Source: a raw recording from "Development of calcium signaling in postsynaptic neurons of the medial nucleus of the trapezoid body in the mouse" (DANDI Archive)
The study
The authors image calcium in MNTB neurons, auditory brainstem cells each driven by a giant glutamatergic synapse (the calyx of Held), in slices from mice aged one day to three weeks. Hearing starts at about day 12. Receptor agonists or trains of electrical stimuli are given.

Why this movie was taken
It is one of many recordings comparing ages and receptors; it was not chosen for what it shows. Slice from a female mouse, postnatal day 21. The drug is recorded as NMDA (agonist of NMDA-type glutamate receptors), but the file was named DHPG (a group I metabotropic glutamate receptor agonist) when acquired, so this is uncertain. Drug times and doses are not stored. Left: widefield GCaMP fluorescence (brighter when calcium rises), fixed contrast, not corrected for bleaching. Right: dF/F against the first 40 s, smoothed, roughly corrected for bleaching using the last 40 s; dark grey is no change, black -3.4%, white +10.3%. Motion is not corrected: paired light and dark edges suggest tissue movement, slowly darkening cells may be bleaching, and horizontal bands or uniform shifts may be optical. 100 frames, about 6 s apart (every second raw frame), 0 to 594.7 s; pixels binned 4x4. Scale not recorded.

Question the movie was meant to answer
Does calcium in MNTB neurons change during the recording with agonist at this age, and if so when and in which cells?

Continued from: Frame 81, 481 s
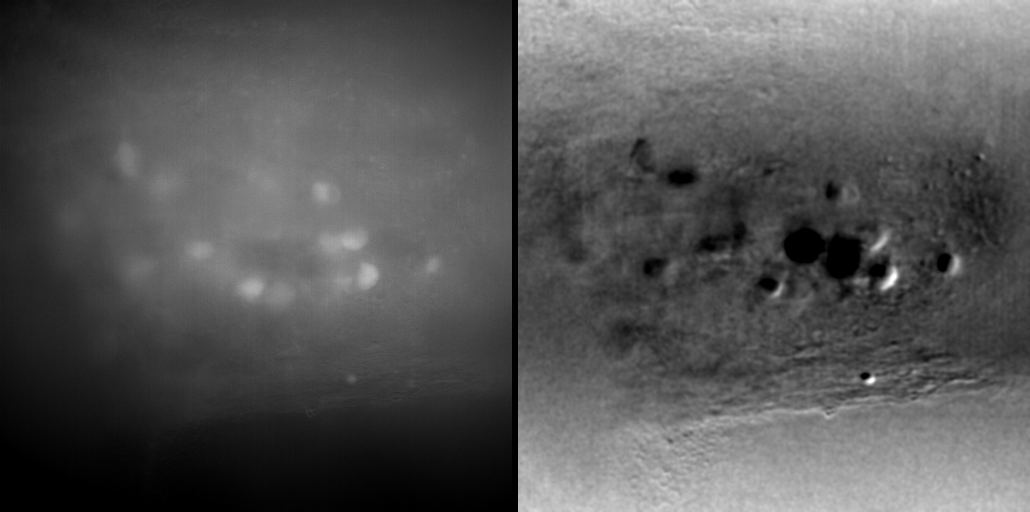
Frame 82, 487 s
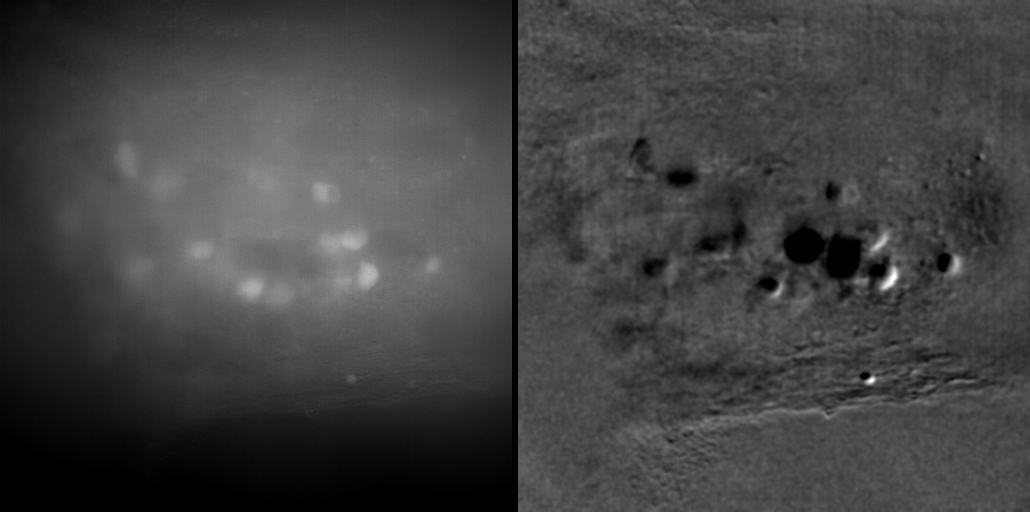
The MNTB neurons do not visibly change their calcium in these six seconds. The outer brightening drops out over tissue and cell-free bath together, so the optical band has gone again and no slice-wide calcium fall is implied. Under the even field, most of the neuropil sits near the same level as the bath, which should contain no GCaMP signal of its own. This argues against a large, diffuse agonist response at this moment, although a slow rise lasting to the end of the recording could be partly removed by the bleaching correction.

The dim soma next to the compact one has a faint light rim, but it was equally faint at 481 s and does not fill the cell, so it fits displacement better than calcium entry. The two neurons that lost GCaMP signal show no recovery, and the crescents on their neighbours keep their direction, so the slice remains displaced without clear further drift.

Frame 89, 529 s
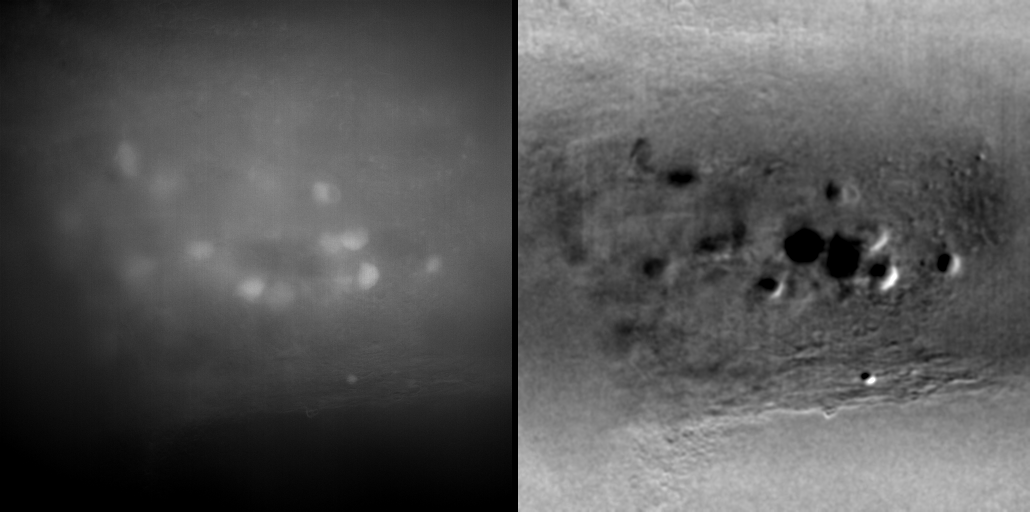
The MNTB neurons hold steady calcium, as far as this recording can show, through 529 s. From 487 to 523 s the field stays nearly even, giving about half a minute without the optical band, and no soma fills with signal or rises and falls between frames. In other neurons, group I mGluRs can trigger slow store-release waves or oscillations lasting many seconds; a strong one here should have been seen at this sampling, whereas brief or very small events could be missed. The brightening at 529 s includes the cell-free bath, so it is the band returning.

The two neurons that lost GCaMP signal remain dark with unchanged outlines, and no third cell joins them, so whatever damaged them is not visibly spreading. The paired crescents on their neighbours and the relief along the edge fibres also hold, showing that the slice remains displaced but nearly still.

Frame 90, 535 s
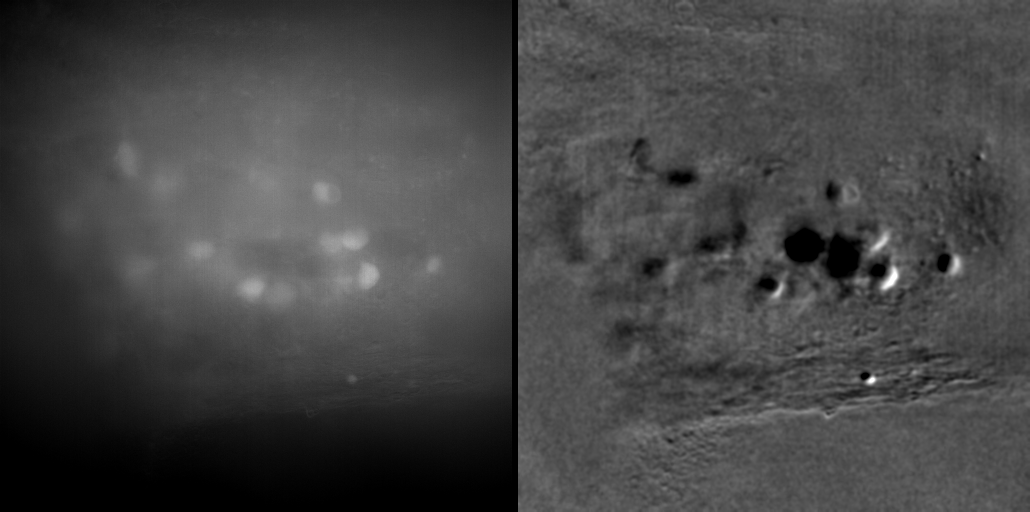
The MNTB neurons do not visibly change their calcium in these six seconds. The outer brightening disappears from tissue and cell-free bath together, so the optical band has dropped out again and no slice-wide calcium fall is implied. Under the even field no soma fills with signal, and the neuropil lies close to the bath level apart from local mottling.

The two neurons that lost GCaMP signal keep their filled deficits this late in the recording, close to the final period used for bleaching correction. The correction therefore has not erased lasting changes confined to single cells, so a large, sustained calcium rise in one soma would probably also have survived it; a slow rise shared by the whole field might not. The crescents on the neighbouring somata and the small body among the edge fibres keep their size and direction, so the slice remains displaced without clear further drift.

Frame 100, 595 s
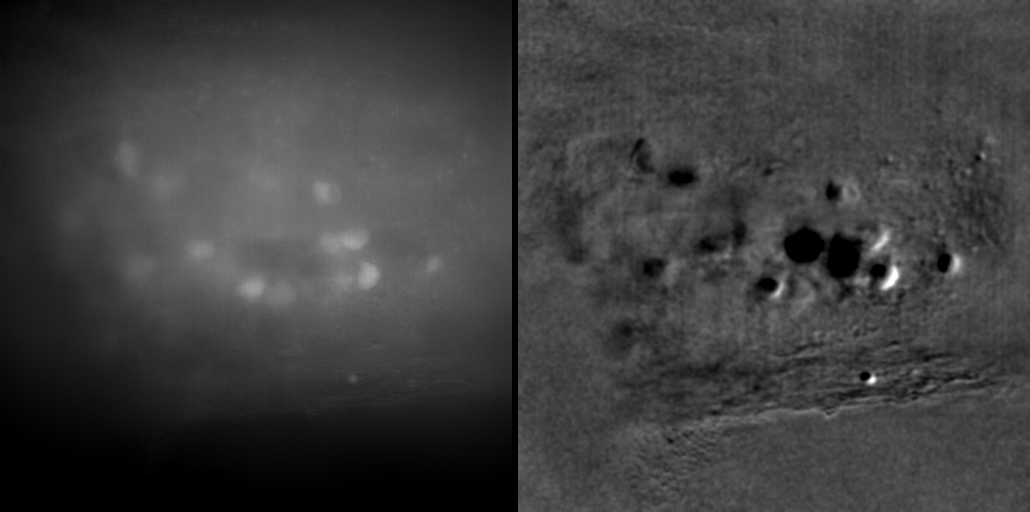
The MNTB neurons finish the recording without a detectable agonist-evoked calcium rise. From 535 to 595 s no soma fills with signal. The broad brightening at 541 s, and again at 559 and 565 s, includes the cell-free bath and drops out between and afterwards, so it is optical. The crescents keep their direction while the slice slips slightly further sideways by about 541 s, then stays nearly still.

The two neurons that lost GCaMP signal, one from about 42 s and the other steeply from about 318 s, never recover. The first now lies in a gap no brighter than the surrounding neuropil, which fits escaped indicator better than a soma returning to low resting calcium, though it does not prove membrane rupture.

Weak NMDA-receptor or group I mGluR signalling could explain the absence of responses, but age alone probably does not, since somata do respond in another NMDA recording of this series at P21. Poor health of these cells, an ineffective or different drug, or a dose that did not reach them are equally open: the drug's identity, dose and timing are unknown, and nothing in this slice shows that these cells could respond. Small, brief or slow field-wide rises could also have been missed.

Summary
MNTB principal neurons relay each calyx of Held input as precisely timed inhibition. Calcium can enter them through NMDA receptors and voltage-gated channels or leave IP3-sensitive stores after group I mGluR activation, and a soma-filling rise in GCaMP signal would report either. From 0 to 595 s no soma showed a clear one.

The clear cellular events were losses. One central neuron began to dim at 42 s, lost two thirds of its glow by 60 s and was level with its surroundings by about 100 s, falling exponentially with a time constant near 17 s. The adjacent neuron in the bright cluster faded slowly to about two thirds by 312 s, then fell steeply from 318 s, about half as fast, to roughly an eighth by about 414 s. Neither recovered. Membrane failure with escape of cytosolic indicator is the likeliest cause, though not proven. The other somata dimmed together from about 120 s as the slice began to drift, and later some brightened by about half a percent while others faded; focus change, tilt and bleaching fit best. The slice stretched as it drifted, with a brief shift at about 204-240 s and a slide toward its margin at 426-457 s. Broad brightening that included the cell-free bath was optical.

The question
I saw no agonist-evoked calcium rise in any visible MNTB neuron, so there is no response time or responding cell to name. The movie answers only partly. In another P21 NMDA recording of this series, about half the brightest somata rose above their surroundings by about 1.5-2% from about 165 s; the same measurement here found every soma flat or falling over that period. This argues against a response of that size, and against age alone as the reason. The nearly even fields at 396, 457 and 487-523 s show no filled, brightening soma, and the crescents at 445, 481 and 595 s are displacement edges. The two losses could include a calcium fall, but nothing ties them to drug, and the first began well before that other recording's response. Small, brief or slow field-wide rises could be missed. Without drug identity, timing, dose or a positive control in this slice, the absence cannot be assigned to weak NMDA-receptor or mGluR signalling.

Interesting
First, two neurons lost their signal without a visible preceding calcium rise. This could be membrane rupture in cells injured by slicing, with the indicator perhaps already saturated. I am confident the losses are real, moderately confident of rupture. Another P21 recording also shows a soma disappearing at about 42-48 s, so this may be a recurring weakness of older slices. Adding propidium iodide, with a calcium-insensitive red protein to separate leakage from calcium fall, would test it.

Second, the two lost neurons are neighbours, failing about four and a half minutes apart, and the second was already partly dim at 234 s. They may share damage or local stress, or this may be chance; confidence in a link is low. Mapping losses across many slices, with and without agonist, against a random spatial model and recording depth would help.

Third, somatic GCaMP brightness differs greatly between neurons from the start. This could reflect expression, depth, resting calcium or poor health; the difference is clear, its cause is not. In cortical slices, GCaMP-filled, calcium-loaded neurons are injured and do not join network activity (PMC11232372), so the brightest cells here might be the least able to respond. Ratiometric or lifetime calcium imaging with confocal sectioning and a viability dye could show whether bright cells are likelier to fail.

